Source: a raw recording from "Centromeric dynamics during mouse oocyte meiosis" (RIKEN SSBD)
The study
The collection holds confocal time-lapses of mouse oocytes in meiosis, made to study SUMO, PIAS ligases, Sgo2 and PP2A at centromeres, and centromeric cohesion.

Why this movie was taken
It is one of several recordings of oocytes expressing mNeonGreen-PIAS1(dn)-CENP-C (green). PIAS1(dn) is the dominant-negative C350S form of this SUMO ligase; the CENP-C part presumably directs it to centromeres. Sister files show oocytes with mNeonGreen-CENP-C alone, apparently the control. Magenta is H2B-mCherry (chromosomes). There is one fluorescence panel and no transmitted light, so the cell outline is not shown directly. Each frame is a maximum projection of 10 planes 2.7 µm apart, so depth is lost and objects can overlap. Scale 0.068 µm per pixel, field 30 µm; 45 frames, about 20.1 min apart, 0 to 882.5 min, so quick events can fall between frames. The stage at the first frame, the mouse strain and any drug treatment are not recorded. Whole-field jumps are probably re-centring. Images are smoothed, gamma 0.8, with fixed contrast per channel; a weak channel may show mostly background, and bleaching is uncorrected.

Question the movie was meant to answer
When a dominant-negative SUMO ligase is fused to CENP-C, how do the chromosomes and the green fusion signal behave over time in meiosis?

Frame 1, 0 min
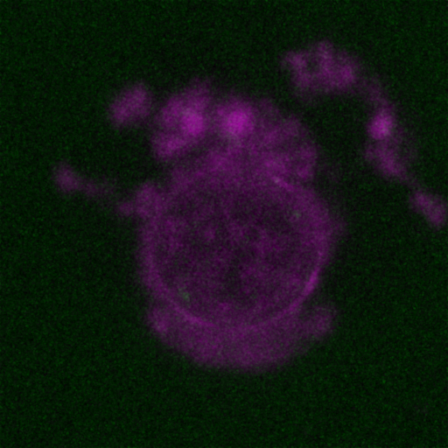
This mouse oocyte still appears to be in prophase I arrest, with its chromatin packed around a large nucleolus in an intact germinal vesicle. H2B-mCherry marks a thin shell and thicker caps around a dim sphere about 12 µm across, which is nucleolus-sized and too small for a whole germinal vesicle. Strands and clumps of chromatin extend away from it. This resembles the "surrounded nucleolus" state, which in other work marks full-grown, transcriptionally quiet oocytes ready to resume meiosis. Individual bivalents are not resolved. The brighter knots are probably chromocentres, where pericentromeric heterochromatin clusters.

After the envelope breaks down, homologues joined by chiasmata normally condense, attach to a spindle through their kinetochores and separate at anaphase I, when separase cuts arm cohesin. Sgo2 and PP2A protect centromeric cohesin, so sister chromatids stay paired until meiosis II.

CENP-C anchors the inner kinetochore. Fusing it to ligase-dead PIAS1 should interfere with SUMO conjugation at centromeres, testing whether alignment, segregation or cohesion depends on it. The mNeonGreen fusion forms only a few faint foci at the nucleolar rim and over the chromatin knots, and its diffuse signal is lower over the nuclear region than in the surrounding cytoplasm. Oocytes of this series expressing CENP-C without PIAS1 already carry bright foci at this stage. The added PIAS1 therefore probably limits nuclear entry or centromere loading in prophase, although low expression could also contribute.

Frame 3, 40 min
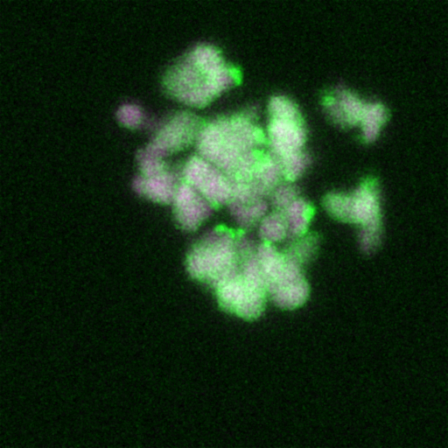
The oocyte has resumed meiosis: the nucleolus has disassembled and the chromatin has condensed into chromosomes. By 20 min the nucleolar shell had collapsed into a compact knot with trailing strands, and by 40 min H2B-mCherry marks short, thick bodies, probably bivalents, too overlapped to count. The speed fits germinal vesicle breakdown with Cdk1 and condensin activity, though the envelope itself is not imaged.

The fusion loads as the nucleus opens. At 20 min it forms discrete foci on or beside dense chromatin knots, which supports the centromere loading left open earlier, and a thin coat already covers the other chromatin. By 40 min the foci are much brighter, often at chromosome edges or ends, as expected for telocentric mouse chromosomes, and the coat over whole chromosomes is about five times stronger relative to H2B-mCherry. Envelope breakdown probably gave the cytoplasmic pool access to chromatin; continuing translation could contribute. Oocytes expressing CENP-C without PIAS1 also coat their arms around this stage, so PIAS1's DNA-binding SAP domain is not needed for such binding, and CENP-C's own nucleosome contacts are the simpler explanation. Any SUMO interference may therefore reach beyond centromeres. The chromosomes remain clustered without an aligned plate.

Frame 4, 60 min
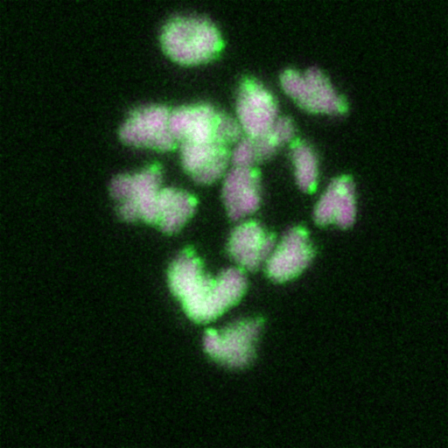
The oocyte is in early prometaphase I, and its chromosomes have separated from the 40 min cluster into mostly distinct, compact bodies with clear gaps between them. Overlap still prevents a count of the 20 bivalents expected in mouse. Condensin-driven compaction and loss of contacts between chromosomes probably contribute. In other mouse oocytes, the growing microtubule ball also pushes chromosomes outward at this stage, but no spindle is visible here. The group has lengthened along one axis to about 24 µm, without forming a plate.

The merged centromere clusters have largely dispersed, so the fusion now marks small foci at chromosome ends and edges. One short rod carries a focus at each end, as expected for a bivalent whose homologous centromeres point apart while chiasmata hold the arms together. This strengthens the case for centromere loading. The fusion still coats the arms, so binding there outlasts the initial loading. Ligase-dead PIAS1 has not visibly blocked condensation or individualisation.

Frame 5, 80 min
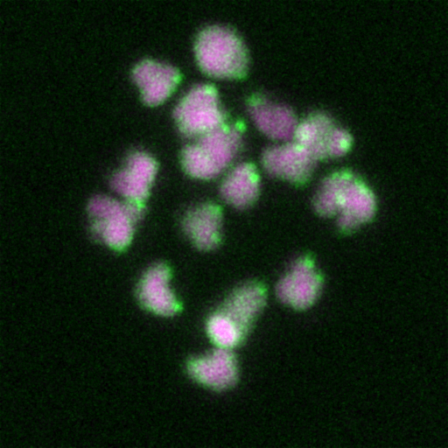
The oocyte remains in prometaphase I, with its chromosomes spreading farther apart and still no metaphase plate. The group has widened from about 16 to 19 µm while staying about 24 µm long, and a larger chromosome-free space has opened inside it. In other mouse oocytes, microtubules carry chromosomes to the surface of the forming spindle, producing a belt before alignment. A similar outward push is plausible here, but the spindle is not labelled and flattened depth could mimic an open ring.

H2B-mCherry now stands out more strongly against the fusion's arm coat, while end and edge foci persist. The fusion is probably leaving the arms, or its accessible pool is falling, while centromeres hold it more stably; tighter chromatin packing and bleaching could also contribute. One crescent-shaped body, probably a bent bivalent, has foci near both tips facing the same side. Foci across the group point in mixed directions, giving no sign of general bi-orientation yet.

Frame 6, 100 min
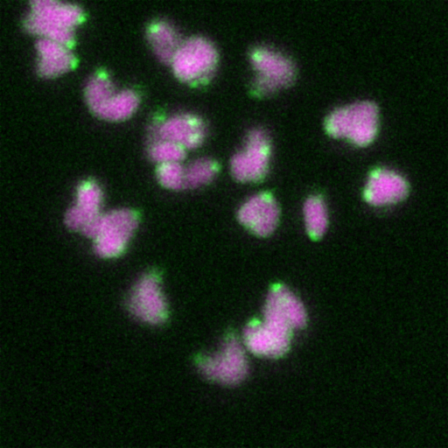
The oocyte is still in prometaphase I, and its chromosomes keep spreading: the group widens from about 19 to 26 µm and now reaches the field edge, so its full length is uncut only in part. Many centromeres now face the interior of the group while the arms point outward. Several V- or U-shaped bodies, probably bivalents, carry the fusion at both tips with the bend facing away. In other mouse oocytes, this orientation appears as microtubules push arms to the surface of the early spindle while kinetochores engage microtubules inside it. That is probably happening here and strengthens the outward-push idea, although the spindle remains unseen. The inward bias also goes beyond the mixed directions noted at 80 min.

One slim rod has a strong focus at one end and a faint one at the other, so a few bivalents may be stretching, but there is no plate or general bi-orientation. The fusion's arm coat weakens further while the foci sharpen, consistent with stabler retention at centromeres.

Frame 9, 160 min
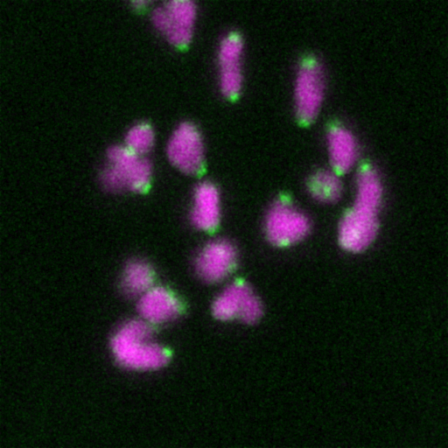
Several bivalents are now being stretched between their homologous centromeres, so the oocyte has moved further into prometaphase I, but congression is incomplete. Between 120 and 140 min more chromosomes became straight rods lying roughly parallel. By 160 min two rods are about 4.5 µm long, against about 3 µm for the slim rod at 100 min, with the fusion at both ends. Microtubules are probably pulling homologous kinetochores apart while arm cohesin and chiasmata resist. The shared axis suggests that the unseen spindle is becoming bipolar, and the narrowing of the visible group from about 26 to 19 µm fits its elongation, although chromosomes leave the field.

Other bivalents remain bent or rounded, some with centromeres facing inward, and the rods sit at different positions along the axis, without a plate. Attachment therefore appears to mature chromosome by chromosome. The fusion's arm coat has faded further while its foci persist, so centromeric ligase-dead PIAS1 has not prevented the first stretching.

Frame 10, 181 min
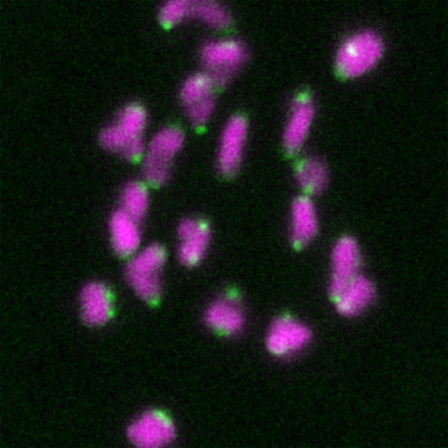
The oocyte is still in prometaphase I, but more bivalents now lie roughly parallel to the group's long axis. Several rods carry the fusion at or near opposite ends, so attachment to the two sides of the unseen spindle is probably spreading through the set. The longest clear rods remain about 4.5 µm, so alignment has spread without stretching individual bivalents further. Chiasmata still appear to hold homologues together.

Congression has not followed: about 18 bodies are visible, though overlap and field edges limit the count, and they stretch across nearly the whole 30 µm field. Many lie along two flanks with a clearer interior, as expected if they line the surface of an elongated spindle. One outlying body on a flank and another beyond the end of the main group have their foci on the side facing inward, suggesting immature attachment. In other mouse oocytes, such attachments are corrected over hours, so this lag alone does not implicate ligase-dead PIAS1. The fusion remains mainly at centromeres.

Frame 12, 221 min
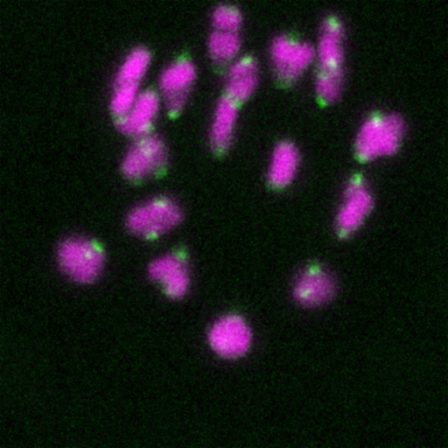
The oocyte remains in prometaphase I, but its bivalents now differ more clearly in how far attachment has matured. Rods carrying the fusion near both ends gather side by side in one half of the group, parallel to its long axis, first as a tight bundle at 201 min and then loosely at 221 min. This suggests partial congression of bivalents pulled from both sides. The longest clear rod reaches about 5 µm, so tension may have increased slightly; a 6 µm body with foci along its middle is probably two bivalents overlapping.

At the other end, rounded or bent bivalents form an arc, and several have centromeres facing the interior. They probably still lie on the unseen spindle's surface with immature attachments, though rods seen end-on could look similar. The outlying body appears to be drawn in: its nearest-neighbour distance falls from about 9 to 6 µm and its foci still face inward, though identity across frames is uncertain. There is no plate or homologue separation.

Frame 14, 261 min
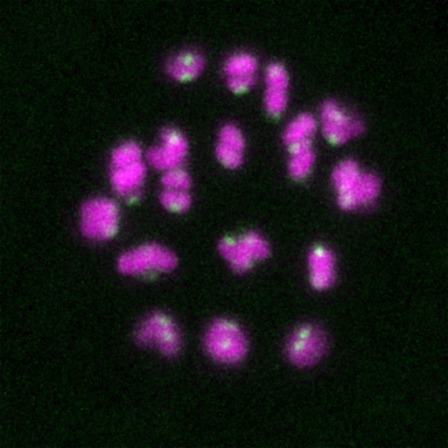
The oocyte remains in prometaphase I, and its bivalents have gathered into a rounder, more compact group without forming a plate. Most of the contraction occurs by 241 min, from about 24 to 21 µm along both axes. The outlying body joins the flank, which supports the idea that spindle microtubules drew it in.

The stretched rods have not consolidated their alignment. By 261 min clear rods are only about 3 to 4 µm long, against about 5 µm before, and bivalents are spaced around an open interior. The bundling I read as partial congression at 221 min was therefore transient, or partly a matter of viewing angle. Kinetochores may have released unstable attachments, relaxing the bivalents, or the unseen spindle may have tilted, which would foreshorten rods.

Several bodies have a waist, probably homologues still joined through chiasmata, and none has clearly separated. The fusion's foci have dimmed by about a tenth since 221 min, as part of a slow decline since 100 min that the cytoplasmic fusion signal shares. A shrinking pool or bleaching would explain both; loss from centromeres alone would not explain the cytoplasmic fall.

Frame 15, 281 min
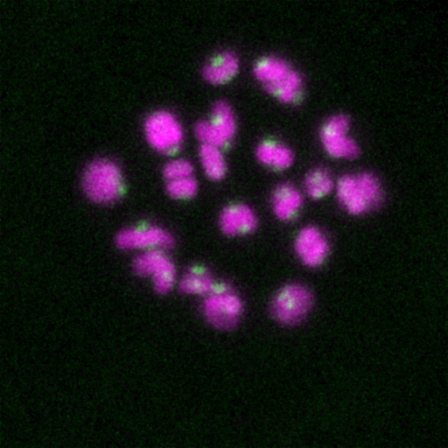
The oocyte is still in prometaphase I, and its bivalents are drawing closer together without aligning. The group shortens from about 22 to 19 µm along one axis and stays about 20 µm wide, mainly because bodies at one end move inward. Short bivalents now occupy more of the interior, where space was open at 261 min. Microtubules may be carrying them inward, although a tilting spindle seen in projection could look similar.

Several interior bodies carry the fusion on roughly opposite sides, but most are compact and only 2.5 to 3 µm long. Their homologues may be oriented apart without strong stretching, or their long axes may point through the depth. Peripheral bodies still have foci facing inward, so immature attachment probably persists there.

About 19 bodies are distinguishable, close to the 20 bivalents expected, which argues against widespread homologue separation. The foci dim slightly, together with the cytoplasmic signal, so the slow decline continues without showing a specific loss from centromeres.

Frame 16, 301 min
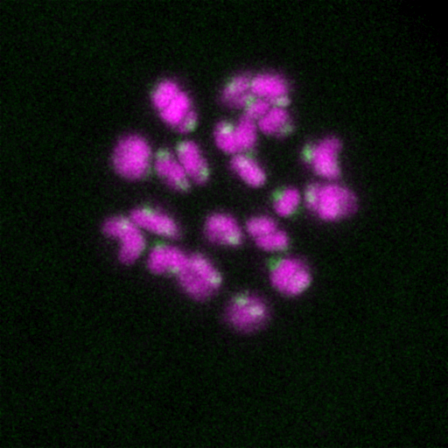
The bivalents are re-orienting along a shared axis, so bipolar attachment is probably being rebuilt in this prometaphase I oocyte. Several rods scattered through the group now lie nearly parallel. Two neighbours about 3.5 µm long carry the fusion at both ends, as expected when homologous kinetochores are pulled apart while chiasmata hold. The unseen spindle has probably become more bipolar or tilted back into the viewing plane, which would support foreshortening as part of the earlier shortening.

The group also contracts, from about 20 × 19 to 17 × 18 µm, yet the rods sit at many positions along the common axis, so orientation is running ahead of congression and there is no plate. A few peripheral bodies still have foci facing inward, suggesting lagging attachment.

Roughly 19 to 20 bodies remain, with no clear homologue separation. The fusion's foci persist, some standing out from the chromatin edge, perhaps where centromeres are drawn outward under pull.

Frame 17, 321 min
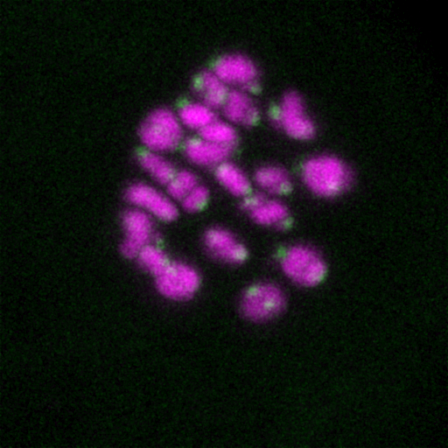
The bivalents keep bi-orienting without finishing congression, so the oocyte remains in prometaphase I. More rods now share the axis that emerged at 301 min, and several on the crowded flank lie side by side, as in a partial plate. Others stay scattered across the opposite half, leaving the set lopsided, and the group narrows only slightly, to about 16 × 18 µm.

The fusion sits near both ends of more bodies, including an interior one with foci about 3 µm apart. More foci project beyond the chromatin, which supports microtubule pull on kinetochores while chiasmata hold homologues together. Clear single rods remain about 3 to 3.5 µm long; longer chains are probably neighbours overlapping end to end.

Two peripheral bodies still show a focus only on their inner side, so attachment maturation remains uneven. About 20 bodies are distinguishable, with no sign of anaphase. Ligase-dead PIAS1 has not prevented bi-orientation, but whether it slows alignment needs the control.

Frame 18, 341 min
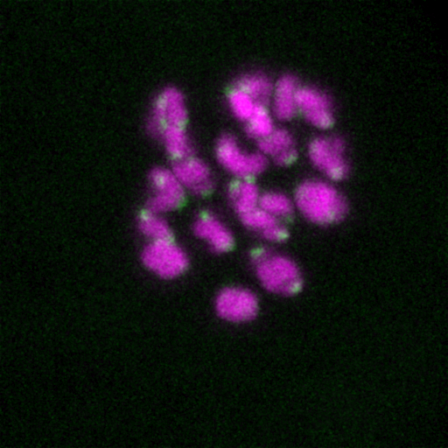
The oocyte remains in prometaphase I, and its bivalents keep their bipolar orientation while still changing position. The side-by-side group that I read as a partial plate at 321 min has not held: a gap now separates one flank from the rest, and the bivalents form several loose clusters. Spindle microtubules are probably still moving chromosomes and turning over attachments, although spindle rotation could also rearrange the projection. The set contracts only slightly, to about 14 × 17 µm.

Many rods still share the earlier axis. One peripheral bivalent has foci at opposite ends about 3.5 µm apart, against 2.8 µm for its probable counterpart at 321 min, and its chromatin tapers toward the inner focus, as expected under kinetochore pull. A bent body and a round one without clear foci show that orientation remains uneven, though foci could fall between planes. About 20 bodies remain, arguing against anaphase, and the fusion persists at centromeres.

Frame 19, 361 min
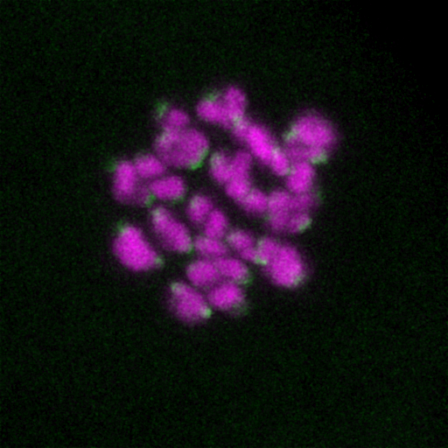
The bivalents have become more uniformly bi-oriented, but the oocyte is still in prometaphase I without a plate. Most bodies with paired fusion foci now carry them at opposite ends along the shared axis, including several at the periphery, where round bodies lacked clear foci at 341 min. Three clear examples have foci about 2.6 to 3.2 µm apart. Immature attachments are probably being corrected at the edge of the unseen spindle, although refocusing or rotation could also reveal such foci.

The loose clusters have drawn together into a rounder set, about 15 × 16 µm, with little net congression: bivalents still occupy many positions along the axis. The set also appears to be nearing the cell surface, its centre now about 13 µm from the edge of the fusion's cytoplasmic signal, against about 16 µm at 301 min. In other mouse oocytes the spindle moves to the cortex before anaphase I, which lets the division be asymmetric (PMC6168559); that is probably under way here, though the spindle itself is unseen.

More than 20 lobes are visible, but many touch as waisted pairs, total H2B-mCherry is unchanged and no two chromosome groups have separated, so chiasmata probably still hold. The fusion remains centromeric.

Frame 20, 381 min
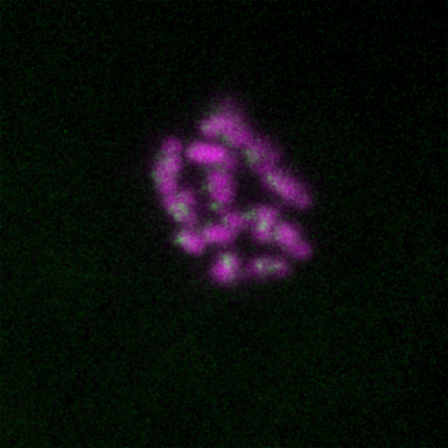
The bivalents have abruptly reorganised, and the oocyte has probably entered anaphase I, though a second chromosome set is not visible. The group shrinks from about 15 × 16 to 11 × 13 µm, and only about 13 to 15 bodies can be distinguished. Many are dimmer, narrower rods, and the total projected H2B-mCherry signal falls to about 42% of its 361 min value, as expected if each body now contains one homologue instead of two and the partner set has left the imaged depth.

The fusion no longer sits mainly at opposite ends. Several rods carry it near mid-length, and one has two foci about 1.2 µm apart between its outer arms. This fits sister chromatids whose arms have splayed after separase cut arm cohesin, while Sgo2-PP2A protects the centromeric link. The fusion also begins to coat the chromosomes again, its coat doubling relative to H2B-mCherry, which suggests that a cell-cycle switch such as falling Cdk1 activity restores arm binding.

The main alternative is a metaphase I plate turned end-on, which would also compact the group and move foci over the chromatin. End-on bivalents should look brighter rather than dimmer, however, so homologue separation is favoured.

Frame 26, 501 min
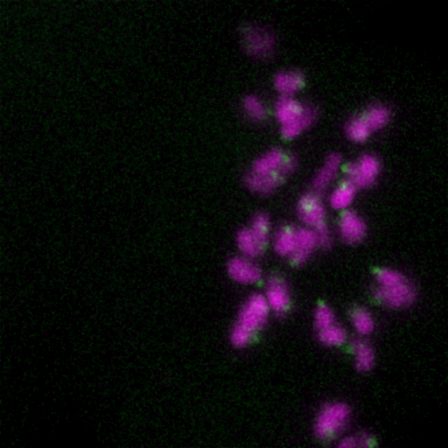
The oocyte has completed homologue separation, and its chromosomes go straight on to a condensed, scattered state without rebuilding a nucleus. By 401-421 min they packed into a mass about 7 × 10 µm, with many centromeric foci along one edge, as expected when centromeres lead poleward. The fusion meanwhile coated whole chromosomes again, reaching about three times its 361 min level relative to H2B-mCherry. It largely left them by 441 min and is centromeric again by 461 min. CENP-C without PIAS1 recoats chromosomes at this stage too, so the burst probably reflects the cell cycle, perhaps low Cdk1 activity, and not ligase-dead PIAS1.

At 441 min two sets lie about 20 µm apart, and together they carry about 90% of the H2B-mCherry seen before 381 min, which supports anaphase I by then. The set followed afterwards lies in a small compartment, about 15 µm in radius, whose edge passes within a few micrometres of it. It is therefore probably in the first polar body; the 421 min set, facing brighter cytoplasm with its centromeres, may instead have been the oocyte's, with the view switching when it was re-centred.

The followed set loosens at 461 min and disperses by 501 min across nearly the whole field. At least 20 bodies are visible. Some are two-lobed, probably dyads; several small ones carry one focus at an end, resembling single chromatids. Centromeric cohesion may be failing in part, although overlap and edge-on dyads leave this unproven.

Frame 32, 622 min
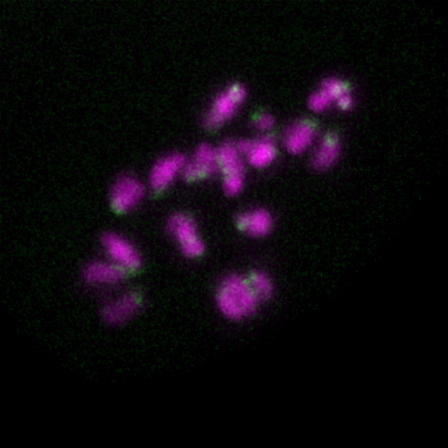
The chromosomes fail to settle into a metaphase II plate and hold in a condensed, meiosis II-like state, probably inside the first polar body. They regroup between every pair of frames, and at 622 min still spread across about 18 × 16 µm. About half form a loose curved row, but earlier groupings dissolved within 20 min. Unstable kinetochore attachments, or a poorly organised spindle in so small a cell, probably drive this movement, although the spindle is unseen and rotation could contribute.

At 582 min a body about 5 µm long carries foci near its middle, as expected for sisters joined at their centromeres with arms splayed. By contrast, small bodies with one terminal focus recur, and at 622 min several compact rods carry the fusion only at one end. Separated chromatids cannot bi-orient, so partial cohesion loss could explain some of the disorder. Yet only about 15 to 22 bodies are distinguishable, well short of the 40 expected from complete separation.

The fusion's dim cytoplasmic signal ends at a tightly curved edge a few micrometres away, with a radius of about 14 µm at 562 min. A full-grown mouse oocyte would curve far more gently, so a lack of alignment here says little about the oocyte's own meiosis II.

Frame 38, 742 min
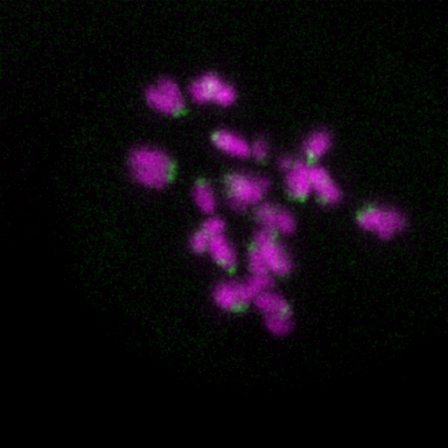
The chromosomes stay condensed and mobile without forming a plate or completing a second division. By 662 min they string out across almost the whole field, with a few beyond a gap, but by 682 min the set is back to about 16 µm. This was therefore transient scattering, not anaphase II. Unstable microtubule attachments remain a likely cause, though the spindle is unseen.

At 742 min bodies differ strongly in size: slim rods about 2 to 2.5 µm long with one terminal focus, probably single chromatids, lie beside bodies about 3 µm across with foci along one edge, probably dyads or clumped chromosomes. Partial cohesion loss remains plausible, but overlap prevents proof. The fusion stays at centromeres.

The fusion's cytoplasmic edge now surrounds about half of the set with a radius of roughly 15 µm, far below a full-grown mouse oocyte's. These are most likely first polar body chromosomes, whose disorder could be unrelated to ligase-dead PIAS1.

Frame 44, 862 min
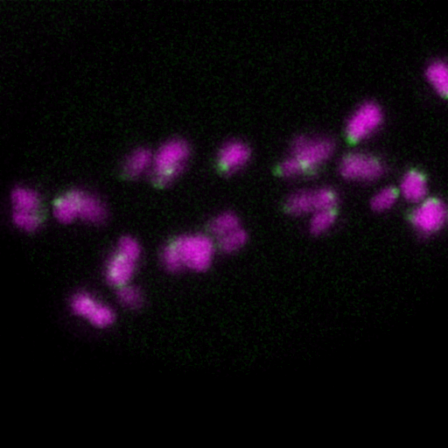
The chromosomes remain condensed in a meiosis II-like state, alternately gathering and scattering without aligning. From about 18 µm across at 742 min, they open into an arc by 782 min, gather at 802 min, stretch diagonally at 822 min, partly regroup at 842 min, then spread across the whole field, at least 29 µm. Each arrangement dissolves within a frame or two, so the latest spread is not anaphase II. Unstable microtubule attachments or a disorganised spindle probably drive this; rotation could change the shape but hardly the repeated expansion.

Slim rods about 2 µm long with one terminal focus recur, resembling single chromatids, beside two-lobed bodies that are probably dyads. With roughly 20 bodies visible, complete sister separation is unsupported; partial cohesion loss remains possible. The fusion stays centromeric.

The cell outline is now visible for about two-thirds of its circumference. It encloses a compartment about 25 by 32 µm, with brighter cytoplasm of a neighbouring cell, probably the oocyte, beyond a dim gap. The chromosomes span nearly this whole compartment. Such a size is large for a first polar body but far too small for a full-grown oocyte, so they are most likely in the polar body, scattering to its limits.

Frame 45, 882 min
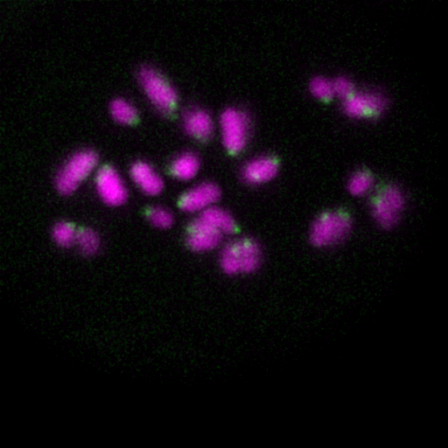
The chromosomes finish the recording still condensed and in a prometaphase II-like state, without a plate or second division. They contract from at least 29 µm to about 24 × 14 µm, leaving roughly six bodies apart from a larger group; this unequal split does not resemble anaphase II. Many centromeres now face the interior, with fusion foci pointing inward from both flanks. As in the 100 min arrangement, kinetochores may be engaging microtubules inside a disorganised spindle while arms lie outward, although no spindle is visible.

Some bodies are two-lobed with paired foci about 1 µm apart at one edge, probably dyads whose centromeric cohesion holds. Slim rods about 2 µm long carry one focus. Across the frames since 501 min, such isolated one-focus bodies have about half the H2B-mCherry of two-focus bodies, as expected for single chromatids, although edge-on dyads seen in projection could look alike. With about 20-22 bodies visible, wholesale cohesion loss is unlikely.

The fusion remains centromeric. The set nearly fills a cell of about 25 × 30 µm, most likely the first polar body, so this disorder cannot be read as the oocyte's failure to reach metaphase II or be linked to ligase-dead PIAS1 from this cell alone.

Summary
In meiosis I, chiasmata hold homologues together against kinetochore pull until separase cuts arm cohesin; protected centromeric cohesin then keeps sisters paired. At 0 min the oocyte appeared to be in prophase arrest, with chromatin around its nucleolus and most of the fusion in the cytoplasm. By 40 min it had resumed meiosis and condensed its chromosomes. The fusion loaded as foci with a thin coat at 20 min, coated the arms strongly at 40 min, then became mainly centromeric by about 160 min. Bivalents spread outward to 100 min, probably moved by an unlabelled spindle, and some stretched between opposite centromeres by 160 min. They partly relaxed by 261 min, re-oriented from 301 min and neared the cell surface by 361 min, without a lasting plate. Homologues separated between 361 and 381 min: total H2B-mCherry fell to about 42%, and two sets together restored about 90% at 441 min. The fusion briefly coated chromosomes again at 381-421 min. The set followed after 441 min stayed condensed and kept scattering and regrouping until 882 min, inside a cell only about 25 × 30 µm, most likely the first polar body.

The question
The movie answers well for meiosis I and little for meiosis II. The fusion is nearly undetectable on chromatin at 0 min, forms foci at 20 min, coats arms at 40-100 min and again at 381-421 min, and stays at centromeres to 882 min, dimming slowly until anaphase. The chromosomes condense, become individual and bi-orient incompletely (160, 301-361 min). Homologue separation was not blocked. One control oocyte with CENP-C alone also separated homologues between 321 and 381 min; two others stayed in meiosis I throughout, so these few cells show no clear acceleration or block by ligase-dead PIAS1. Lack of a plate is not consistent either: a sister oocyte with the fusion formed one before anaphase. The late failure to align (501-882 min) is probably the polar body's. In a sister oocyte with the fusion, transmitted light shows meiosis II chromosomes scattered inside the oocyte itself, whereas the dividing control kept a compact group, so a meiosis II defect is plausible but rests on few cells. SUMO was not measured.

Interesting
1. Ligase-dead PIAS1 changed when CENP-C reached centromeres. Three control oocytes had bright foci at 0 min; three with the fusion had almost none until meiosis resumed. Cytoplasmic retention or blocked loading in prophase could explain this. Confidence is high for the difference, low for the mechanism. Add a nuclear localisation signal, compare ligase-active PIAS1, and measure protein levels.

2. The fusion coated chromosome arms twice, after meiotic resumption and around anaphase I, while centromeric foci persisted. CENP-C alone did the same, so PIAS1 is not required and cell-cycle kinases such as Cdk1 may control arm binding. Confidence is high for the redistribution, low for its cause. Inhibit Cdk1 acutely in prometaphase and measure turnover by photobleaching.

3. Late chromosomes mixed slim one-focus rods, with about half the H2B-mCherry of the others, and two-lobed, paired-focus bodies. Some sisters may have separated early; edge-on dyads are an alternative. Confidence is low to moderate. Count centromeres in spreads of oocyte and polar body separately, and stain Rec8 and Sgo2.

